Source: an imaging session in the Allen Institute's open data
# Fast stripes quiet the visual cortex of a running mouse, except for one thin sheet of cells

This mouse ran for the whole hour. She averaged 33 cm/s, covered about 1.2 km on her disc, and was above 5 cm/s for 99.6% of the time. The session therefore shows primary visual cortex (V1) in one sustained, active state, and in that state an empty grey screen kept many neurons busy. Bold stripes produced less total activity than barely visible ones, and fast stripes suppressed about half of all the cells.

One depth stood apart. About 240 µm below the surface, a sheet of neurons answered the fastest stripes promptly and strongly, while most cells 40 µm beneath it were suppressed.

## The circuit and the experiment

Signals from the eye reach V1 through the thalamus, whose axons end most densely in layer 4. Layer 4 excites layers 2 and 3 above it, which send the result to other cortical areas. Layer 1, at the surface, holds a few scattered inhibitory neurons. Inhibitory cells in every layer are recruited along with the excitatory ones, so more input need not mean more firing.

The mouse, a five-month-old female, made the calcium indicator jGCaMP8s in neurons of all classes, tethered to ribosomes so that mainly cell bodies glow. Most such cells should be excitatory, but the recording cannot tell the classes apart. A two-photon microscope followed 2,162 neurons, about 11 times a second, at eight depths from 39 to 318 µm in a column 400 µm wide.

She had no task. Drifting gratings (broad stripes, 25° per cycle) appeared for 2 s in one of eight directions, separated by 1 s of grey. In two blocks the contrast varied from 5% to 80% while the stripes drifted at one cycle per second (1 Hz). In two others the contrast stayed at 80% and the drift rate varied from 1 to 15 Hz. There were 1,092 gratings, 28 blank trials, and six minutes of grey in the middle. Times run from each grating's onset, which the neurons' responses place one second earlier than the stimulus log does.

Activity is given as ΔF/F, the percentage rise in a cell's fluorescence above its baseline; zero need not mean no spikes. A cell counts as "driven" if its best direction reliably raised it at least 10% ΔF/F above its grey-screen level, on trials other than those used to choose the direction. By that standard 73% of cells were driven by something. All measurements below come from this one session; other work is named as such.

## 1. The faster the stripes, the quieter the column

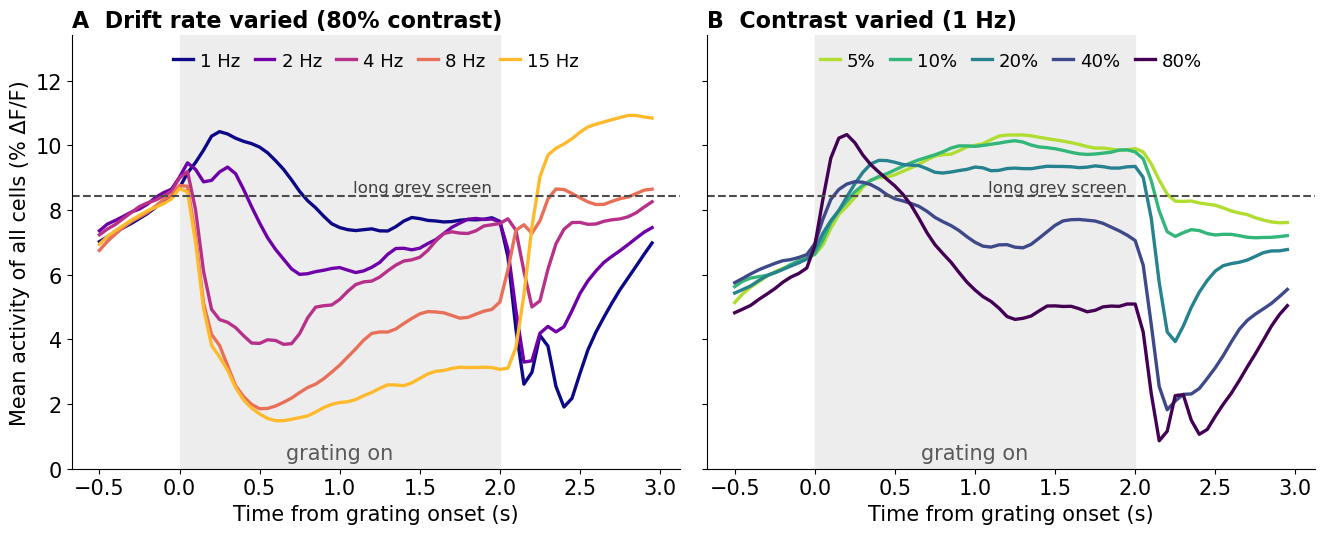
*Mean activity of all cells, averaged over directions. The dashed line is the level during six minutes of grey. 1 Hz in A and 80% in B are the same grating.*

On the long grey screen the average cell sat at 8.4% ΔF/F. Blank trials gave 10.3% in the drift-rate blocks and 7.4% in the contrast blocks, a shift of unknown cause, so gratings are best compared within one kind of block. In the drift-rate blocks a strong 1 Hz grating gave 8.3%, modestly below the blanks, as some cells rose while others fell. Activity then declined with each step in drift rate, to 7.1%, 5.6%, 3.6% and finally 2.5% at 15 Hz (panel A). With the fastest grating the fall was under way by a tenth of a second. Compared with blank trials, 62% of cells were significantly suppressed at 15 Hz, against 27% at 1 Hz.

The mouse's pace does not explain this. On trials where she ran at 28 to 38 cm/s, the slow and fast gratings still gave 8.8% and 2.6%. Glow from neighbouring tissue may account for a part: with that background subtracted in full, the suppressed share was 47%.

A failure of thalamus to follow fast motion seems an unlikely cause. In other work, running strengthened thalamic responses to high drift rates (Aydın et al., 2018, Nature Communications), and some cortical cells here responded vigorously. One possibility is that fast input keeps driving inhibitory neurons after most excitatory cells have ceased to follow it. Another is that the stripes interrupt an input that keeps cells active on grey. Neither was measured.

## 2. A thin sheet carries the fast signal

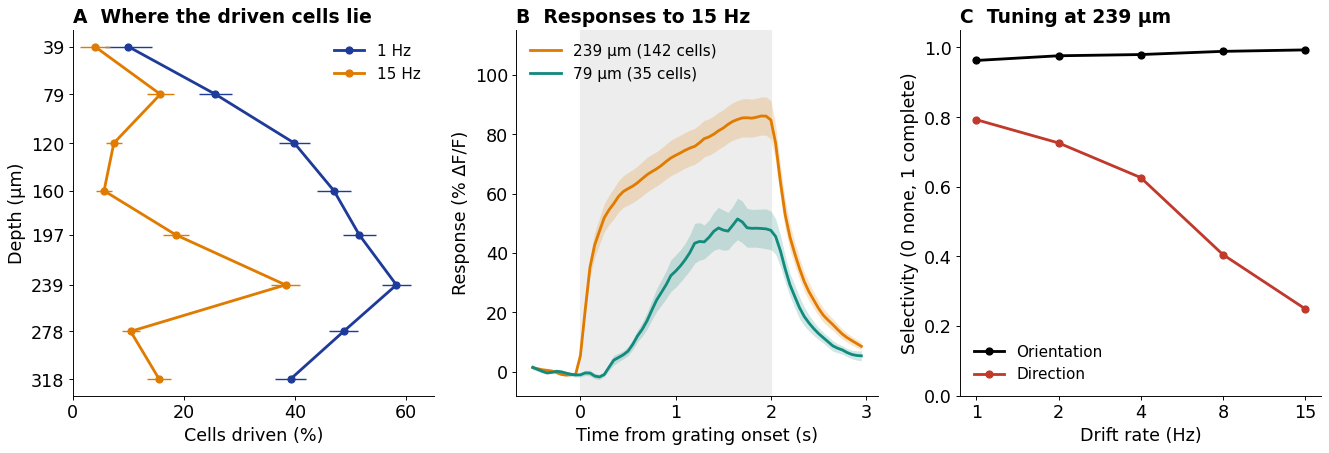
*A: share of cells driven at each depth. B: responses of driven cells to their best direction. C: median selectivity of the 116 cells at 239 µm driven by both 1 and 15 Hz. Bars and bands are standard errors.*

For slow gratings, responsiveness changed smoothly with depth, from 26% of cells at 79 µm to 58% at 239 µm, and then eased off. A rise with depth has been described before (O'Herron et al., 2020, eNeuro). For 15 Hz gratings the profile had a sharp peak. They drove 38% of the cells at 239 µm (142 of 371), but 19% at 197 µm, 10% at 278 µm, and only 6 to 7% at 120 and 160 µm.

The strongest responses were more concentrated still. Of the 112 cells that 15 Hz raised by more than 50% ΔF/F, 72 lay at 239 µm, a depth holding just 17% of the recorded cells. It was the only depth whose mean activity held up during fast stripes, at 8.8% against 8.5% on grey, although about half the cells were suppressed even there. At 278 µm the mean fell from 10.5% to about zero.

The sheet appeared in both drift-rate blocks, half an hour apart, and in all four quarters of the field. It survived full background subtraction and allowance for each cell's noise. Nor was this simply the clearest depth to image, since strong responses to slow gratings were about equally common from 120 to 239 µm.

These neurons accepted a wide range of speeds: 82% were also driven at 1 Hz, typically less strongly. What they reported changed with speed, however (panel C). On a scale from 0 to 1, their selectivity for the orientation of the stripes stayed above 0.95 throughout. Their preference for one direction over its opposite fell from 0.79 at 1 Hz to 0.25 at 15 Hz. Direction selectivity is generally thought to depend on a delay between inputs, and a delay suited to slow motion would stop working when a cycle lasts only 67 ms. The monitor may contribute too, as it draws just four frames per cycle at that rate.

Far above and below the sheet, responses to 15 Hz came late. At 79 µm, 16% of cells were driven, but they took a median of 0.9 s to reach half their peak, against 0.25 s in the sheet (panel B). At 318 µm another 16% were driven and took 0.7 s. Cells at 79 µm answered slow gratings in 0.3 s, so a sluggish indicator is an unlikely cause. The late responses were tuned for orientation, which argues against general arousal.

My guess is that the sheet is the upper edge of layer 4, where direct thalamic excitation is strong enough to outrun inhibition, and that the late cells emerge only as inhibition wanes. Cell bodies were smallest at 239 and 278 µm, as expected near layer 4. But 239 µm is shallow for that layer, no marker confirms it, and thalamic input alone does not explain why the cells just below behave so differently.

## 3. The grey screen keeps a minority of neurons busy

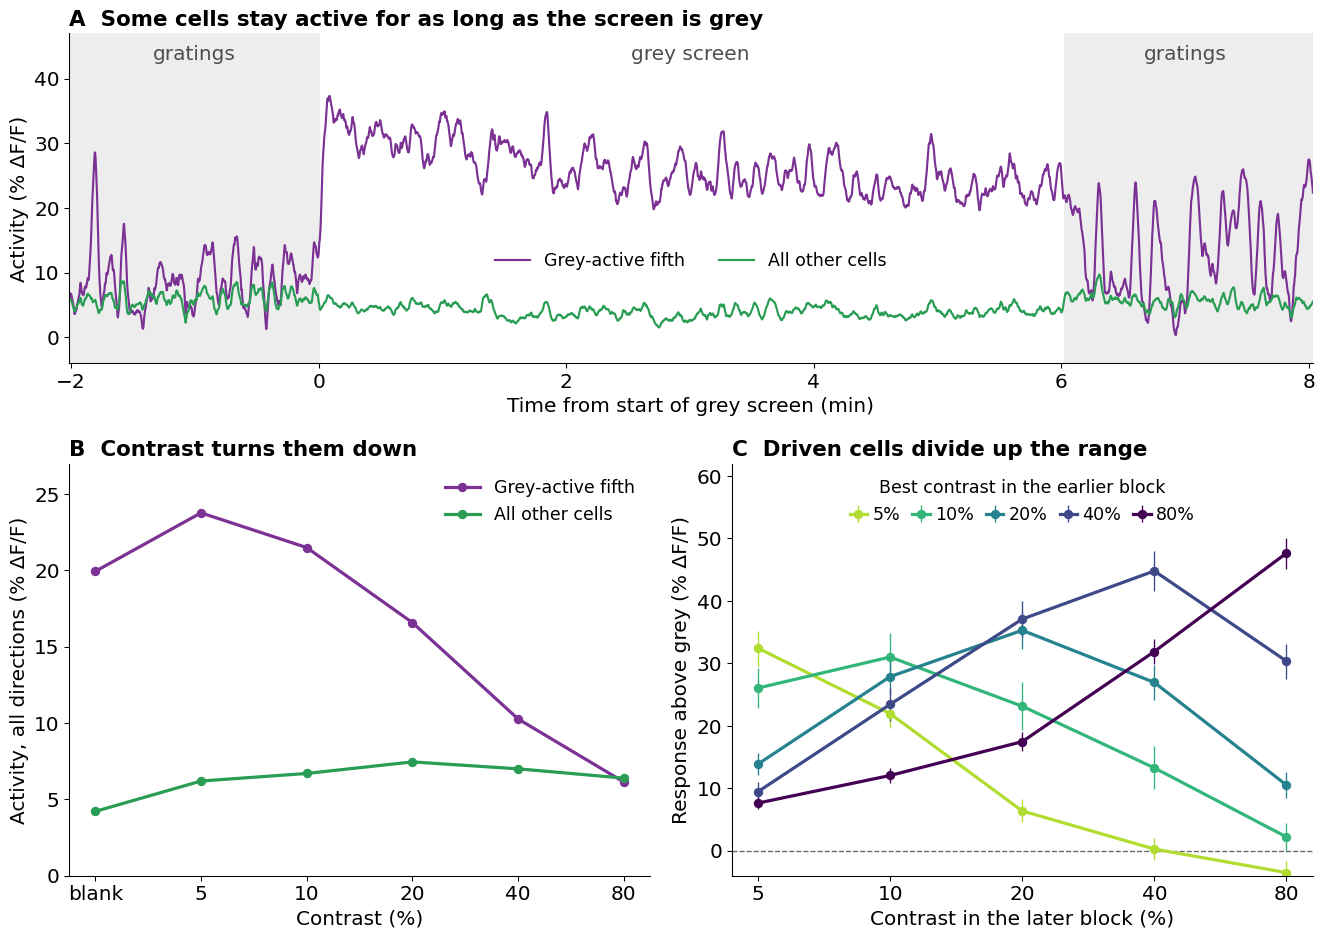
*A and B: means for the fifth of cells most active during the long grey screen, and the rest. C: cells grouped by their best contrast in one block and measured in another.*

Activity without a pattern on the screen was very unevenly shared. The most active fifth of the cells, 433 neurons, supplied 62% of the signal, averaging 26% ΔF/F while the others averaged 4%. They were the top of a continuous range, and two thirds were also driven by some grating. As a group they stayed active for all six minutes, easing from 31% in the first minute to 24% in the last, though single cells mostly came on in repeated bursts. Cells kept their standing between the two halves of the period (correlation 0.96). Grey-active cells made up about 40% of the population at 39 µm, 12% at 79 and 120 µm, and 31% at 278 µm.

The faintest grating held them at 24% ΔF/F, a little above their 20% on blank trials. Further contrast turned them down step by step, to 6% for the strongest (panel B), and 15 Hz stripes suppressed 92% of them. The pattern of activity across cells on grey resembled the pattern under 5% contrast (correlation 0.77) and had no relation to that under 80% contrast (−0.03).

The moment-to-moment fluctuations on grey bore only a faint mark of visual tuning. Pairs of similarly tuned cells fluctuated together with a correlation of 0.02 once running and column-wide changes were discounted. That is tiny, though well above the zero found for shuffled pairs.

A lit, empty screen is known to be an active condition for the mouse visual system. It sustains a rhythm near 60 Hz that comes from the thalamus, grows with running, is strongest in layer 4 and is suppressed by contrast (Saleem et al., 2017, Neuron). The grey-active cells may ride on that input. This is a guess, since calcium imaging cannot see the rhythm and the mouse was never in darkness.

## 4. Cells that no grating drives are often suppressed

No grating drove 589 of the cells, 27% of the total. Yet 15 Hz stripes significantly suppressed 74% of them, or about half with the background subtracted in full. Driven cells were suppressed only somewhat less often. As a group the undriven cells fell from 12.7% ΔF/F on grey to between 2% and 4% under strong slow gratings, and to about zero under the fastest. Most of that fall came from a grey-active minority, whose high level on grey also makes them harder to count as driven.

Undriven cells were commonest at 39 µm, making up two thirds of the 50 cells there, presumably layer 1 interneurons. The mean at this depth fell from 16% ΔF/F on grey to under 5% for a strong slow grating and under 1% at 15 Hz. Inhibitory neurons that express the peptide VIP are known to be suppressed by high contrast (Millman et al., 2020, eLife), and some of these cells may be of that kind. With 433 grey-active cells in the column, many of them deep, the behaviour is unlikely to be confined to one interneuron class.

## 5. Contrast changes which cells fire

Gratings of 5% contrast produced more total activity than gratings of 80%: 9.7% against 6.3% ΔF/F, with the same gap at matched running speeds. The strong grating won only in its opening burst. The overall decline came entirely from the grey-active fifth. The remaining cells held a nearly constant mean, between 6.2% and 7.4%, over a sixteenfold range of contrast.

Beneath that steady mean, cells took turns (panel C above). Of 1,344 cells driven in the contrast blocks, 32% responded best at 5% or 10% contrast, 37% at 20% or 40%, and only 31% at 80%. These preferences lasted. Cells that favoured 5% in the first block responded to it half an hour later with 32% ΔF/F above grey, while the same stripes at 80% left them slightly below grey.

Even at 5% contrast, the population's activity identified which of eight directions had been shown on 99% of held-out trials. The handover was also incomplete enough to keep the code readable: activity patterns taken from 80% gratings identified the direction of 5% gratings 97% of the time.

Millman and colleagues found that running enhances low-contrast responses in layer 2/3. They proposed that VIP cells release excitatory cells from inhibition at low contrast, and that somatostatin interneurons take over at high contrast. They also found that preference for low contrast declines with depth, remaining substantial in layer 4 and almost vanishing in layers 5 and 6. The modest decline over the upper layers here fits that: 36% of driven cells at 79 to 197 µm, and 27% below that.

## 6. Slow stripes leave a lull behind them, and fast stripes do not

The same return to grey had opposite effects depending on what had just ended (first figure, after 2 s). When a strong 1 Hz grating vanished, mean activity across all four blocks dropped from 6.3% to 2.3% ΔF/F, far below the grey level, and it fell on 207 of 217 trials. It reached a trough at about 0.2 s, bounced briefly, and dipped again at 0.4 s. When a 15 Hz grating vanished, activity rose from 3.1% to 9.2%, and it rose on all 105 trials. The changeover lay near 4 Hz.

The lull is at least partly a gap in a handover. The driven cells stop quickly, and the grey-active cells are slow to resume. In the drift-rate blocks they needed 0.7 s to regain half their grey level after a 1 Hz grating, but only 0.3 s after a 15 Hz grating, which had suppressed them more deeply. Recovery therefore does not simply track the depth of suppression, and slow and fast stripes may suppress by different routes. One candidate for the slow route is long-lasting inhibition recruited by the many cortical cells that slow stripes excite.

Responses also ended more abruptly after strong stimuli. In 245 cells driven at both extremes of contrast, the tuned signal halved in 0.3 s after an 80% grating and in 0.55 s after a 5% grating. Even grey-active cells that the strong grating had not driven dipped briefly when it vanished, by 3 to 4% ΔF/F. Both observations suggest an active brake, though a sudden loss of shared excitation could look the same.

## 7. A strong grating gets a larger response when its direction repeats

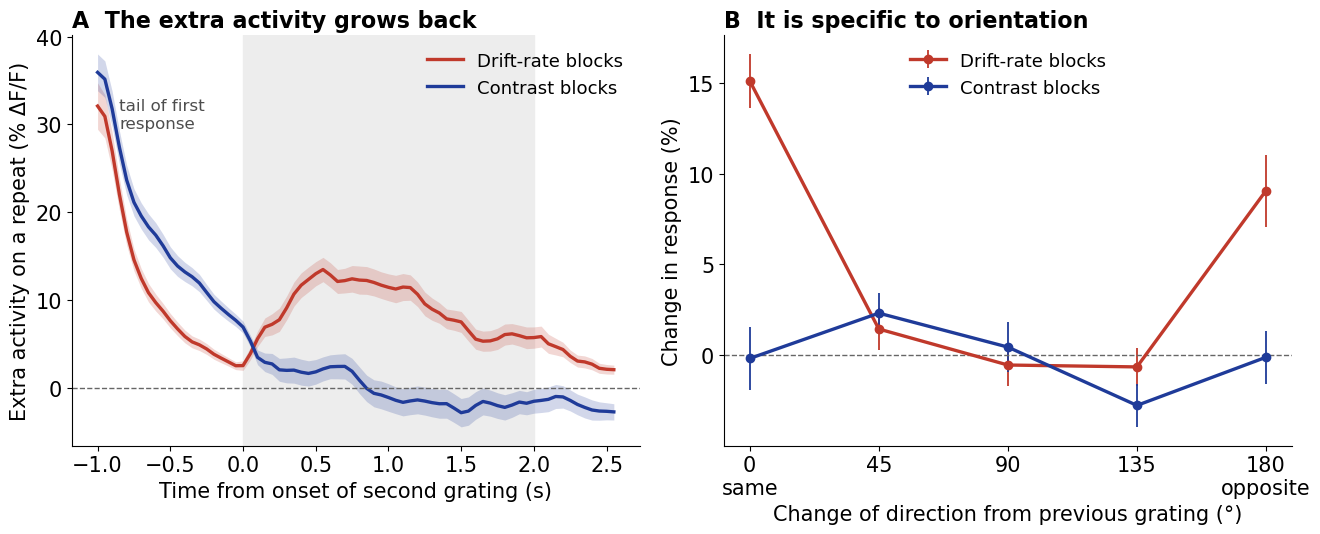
*Responses of the cells that a grating strongly drives, according to the grating before it. Both panels are relative to trials that followed a different orientation. Blue curves pool all contrasts. Bars and bands are standard errors.*

Sensory neurons usually respond less to a repeated stimulus. In the drift-rate blocks, these responded more. When a grating moved in the same direction as the one before, usually at a different rate, the cells it drives responded 15% more strongly than after a different orientation (65 repeats against 407 other trials). The same stripes moving the opposite way gave a 9% boost, and a turn of 45° gave almost none. The boost appeared in both blocks (11% and 18%), with no accompanying rise in running speed. It was 20% when the second grating drifted at 8 to 15 Hz and 7% at 1 to 2 Hz. One intervening trial abolished it.

In the contrast blocks the average boost was nil (0 ± 2%), but that average mixed opposite effects. A repeat at 80% contrast gained 12 ± 3%, whereas one at 5% lost 9 ± 4% (16 and 18 repeats). The boost therefore seems to need a strong, preferably fast, second grating.

Leftover fluorescence from the first response is the obvious rival, and the time course argues against it. The excess had decayed to 2.5% ΔF/F when the second grating began, and then grew back to 13% within half a second. Cells that had barely answered the first grating gained nearly as much, so calcium left within each cell is an unlikely cause.

Other work has shown that many V1 cells gain sensitivity during high-contrast stimulation, under the control of particular interneurons (Heintz et al., 2022, Nature Communications). Responses to fast gratings here also kept climbing throughout the 2 s. One process could explain both the climb and the boost: inhibition onto cells tuned to that orientation weakens with use and has not recovered a second later. This remains a hypothesis.

## What the session adds up to

In this running mouse, a visual stimulus mainly decided which neurons were active, and it often lowered the total. Grey and faint patterns favoured much the same cells. Strong slow patterns turned those down and recruited a largely different set, and fast patterns left a small, orientation-selective group whose strongest members were concentrated at one depth.

The mouse never rested for long enough to show how much of this depends on running. Changes in her pace explained under 1% of the typical cell's trial-to-trial variation, but pupil size and eye movements were not available. The sheet rests on one imaging depth in one column, and it is the result that most needs repeating in another animal, with the layers marked.

